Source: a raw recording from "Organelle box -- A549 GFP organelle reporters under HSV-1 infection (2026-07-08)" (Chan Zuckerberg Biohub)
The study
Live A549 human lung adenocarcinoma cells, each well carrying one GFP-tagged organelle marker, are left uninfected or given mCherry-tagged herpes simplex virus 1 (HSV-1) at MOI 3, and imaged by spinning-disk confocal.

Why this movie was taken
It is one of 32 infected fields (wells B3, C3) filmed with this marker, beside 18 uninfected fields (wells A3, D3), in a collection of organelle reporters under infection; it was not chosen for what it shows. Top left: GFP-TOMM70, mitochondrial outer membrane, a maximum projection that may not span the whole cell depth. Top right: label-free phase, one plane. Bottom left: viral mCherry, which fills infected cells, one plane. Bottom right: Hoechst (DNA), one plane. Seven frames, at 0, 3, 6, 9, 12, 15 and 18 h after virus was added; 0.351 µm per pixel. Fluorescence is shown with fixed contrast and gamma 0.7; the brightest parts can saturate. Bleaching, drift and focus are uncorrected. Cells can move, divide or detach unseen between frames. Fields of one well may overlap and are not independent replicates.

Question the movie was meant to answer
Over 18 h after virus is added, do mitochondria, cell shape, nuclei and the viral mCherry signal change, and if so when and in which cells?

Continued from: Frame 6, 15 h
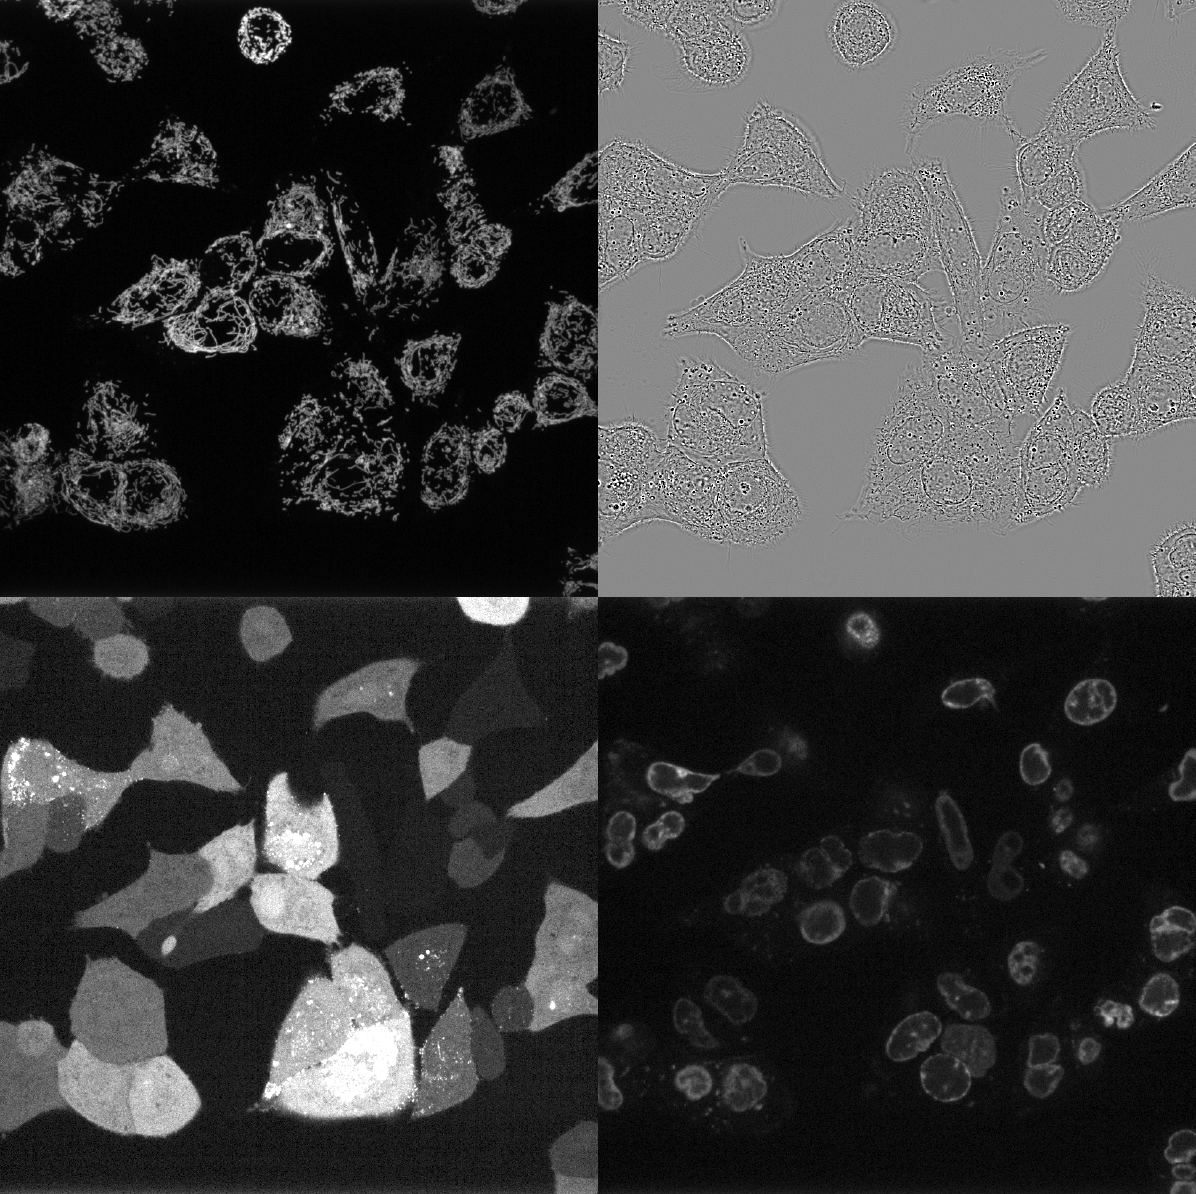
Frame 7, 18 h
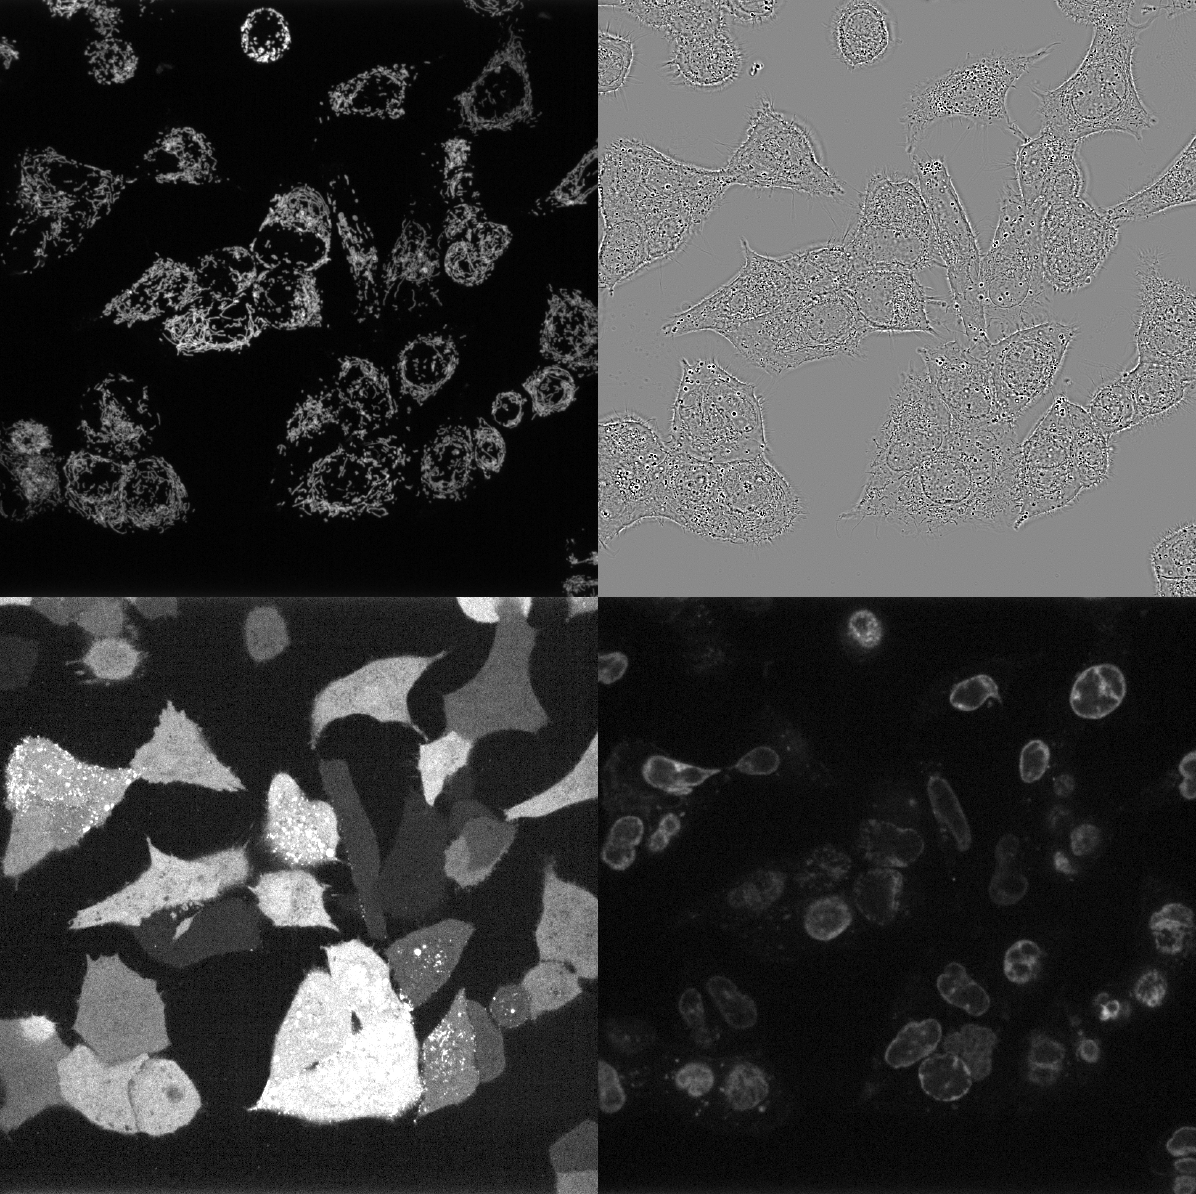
Infection has reached a late stage, and nuclear organisation now seems to fail in several cells. In the central group three nuclei lose their sharp Hoechst rims, becoming faint or granular, and nuclei at the right edge and in the lower-right pair blur or turn granular too. The lower-tip and upper-right nuclei stay crisp, so a field-wide focus shift is an unlikely cause, though local movement out of plane is not excluded. mCherry reports no shared loss of the nuclear boundary: in the right-central cell it stays stronger over the nucleus, whereas in the left-central cell's neighbour the nucleus is now darker than the cytoplasm, perhaps through changed nuclear transport.

The upper-right and spindle-shaped cells now fill with mCherry, at moderate levels, following their earlier chromatin displacement. Puncta spread through the upper central and left-hand cells. The left-central cell and its brighter neighbour now match with no visible mCherry border, suggesting either fusion or converging expression. The lower-left pair also match yet keep a dark line between them, which favours fusion in the borderless pair; but the neighbour did not dim, so mixing alone is not enough and synthesis must have continued.

Mitochondria in the central group lose part of their long perinuclear wrapping, those in the spindle-shaped cell look shorter, and threads over the field return near their 0 h length, probably through altered fission or transport. Several infected cells have spiky, concave edges, consistent with mild retraction, but most remain attached.

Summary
HSV-1 converts A549 nuclei into viral factories, and here it does so cell by cell while most cells stay attached. At 0–3 h no cell makes detectable mCherry, yet mitochondrial threads are already longer at 3 h, as in two other infected fields but not in three uninfected ones. By 6 h a few cells express mCherry, the lower-tip cell's Hoechst is pushed to a rim and strands, probably by replication compartments, and cells begin to retract. By 9 h over a third of the island's area is positive, more nuclei show margination, and the island has shrunk from about three-quarters to three-fifths of the field while uninfected islands spread. By 15–18 h nearly all cells are positive, at very unequal levels. Unequal dose and timing of entry probably explain the early stagger; spread by progeny may contribute later. Mitochondria wrap some infected nuclei at 12–15 h, then become looser and shorter. Two neighbouring pairs lose their visible mCherry border, at 12 and 18 h, suggesting fusion. At 18 h several nuclei, mostly central, lose their sharp Hoechst rims, suggesting late nuclear failure.

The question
Mostly yes. Viral mCherry rises from about 8% of the cell-covered area at 6 h to 37, 64, 80 and 87% at 9, 12, 15 and 18 h. Hoechst margination begins by 6 h in the lower-tip cell, spreads by 9 h and is widespread by 15 h; uninfected nuclei stay textured. Mitochondrial threads lengthen by about a fifth to 6 h, then shorten to near the starting length by 18 h. This rise and fall recurs in two other infected fields and is absent from three uninfected ones, but individual cells differ and perinuclear rings are reversible. Cell shape changes from 6 h, partly before visible mCherry: infected islands contract by 9 h and stay contracted, with transient rounding, whereas uninfected islands spread and divide. Infection is therefore the likely cause at field level; linking a change to one cell's viral load needs more replicates and correction for focus and bleaching. Hoechst also fades in uninfected fields, so dimming alone is not a viral effect.

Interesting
1. Mitochondria lengthen before mCherry is detectable and shorten late. Others report elongated networks in HSV-1-infected fibroblasts, with RIG-I signalling a possible driver [PMC7948757], and fragmentation in infected THP-1 cells [PMC8609356]; these could be successive phases. Fairly sure of the pattern, not of the cause. Test: inactivated virus, and cells lacking MAVS, imaged every 30 minutes from 0 h.

2. Chromatin displacement precedes strong mCherry in several cells: a lower-tip neighbour (9 then 12 h), and the upper-right and spindle-shaped cells (15 then 18 h). In Vero cells, compartment growth and margination go together from about 4 h [PMC6832731]. Fairly sure of the order. Test: image a replication-compartment marker such as ICP8, with and without a viral polymerase inhibitor.

3. The upper-left pair (9 to 12 h) and the left-central pair (15 to 18 h) go from unequal mCherry to one level without a border, while the lower-left pair match but keep theirs. Some HSV-1 mutations cause syncytia [PMC5962101], and another infected field here has several nuclei within one mCherry-filled outline. Moderate confidence. Test: membrane label, and photobleaching one cell to see whether the other loses signal.

4. Puncta do not simply follow mCherry level: the early-expressing lower-left cell stays nearly puncta-free through 18 h, while dimmer right-hand cells carry many. In three cells they first lie over the nucleus (9 h) and later spread, which would fit nuclear assembly then egress, or vesicles moving around the nucleus. Only one plane is seen. Test: z-stacks with capsid, Golgi and lysosome markers.

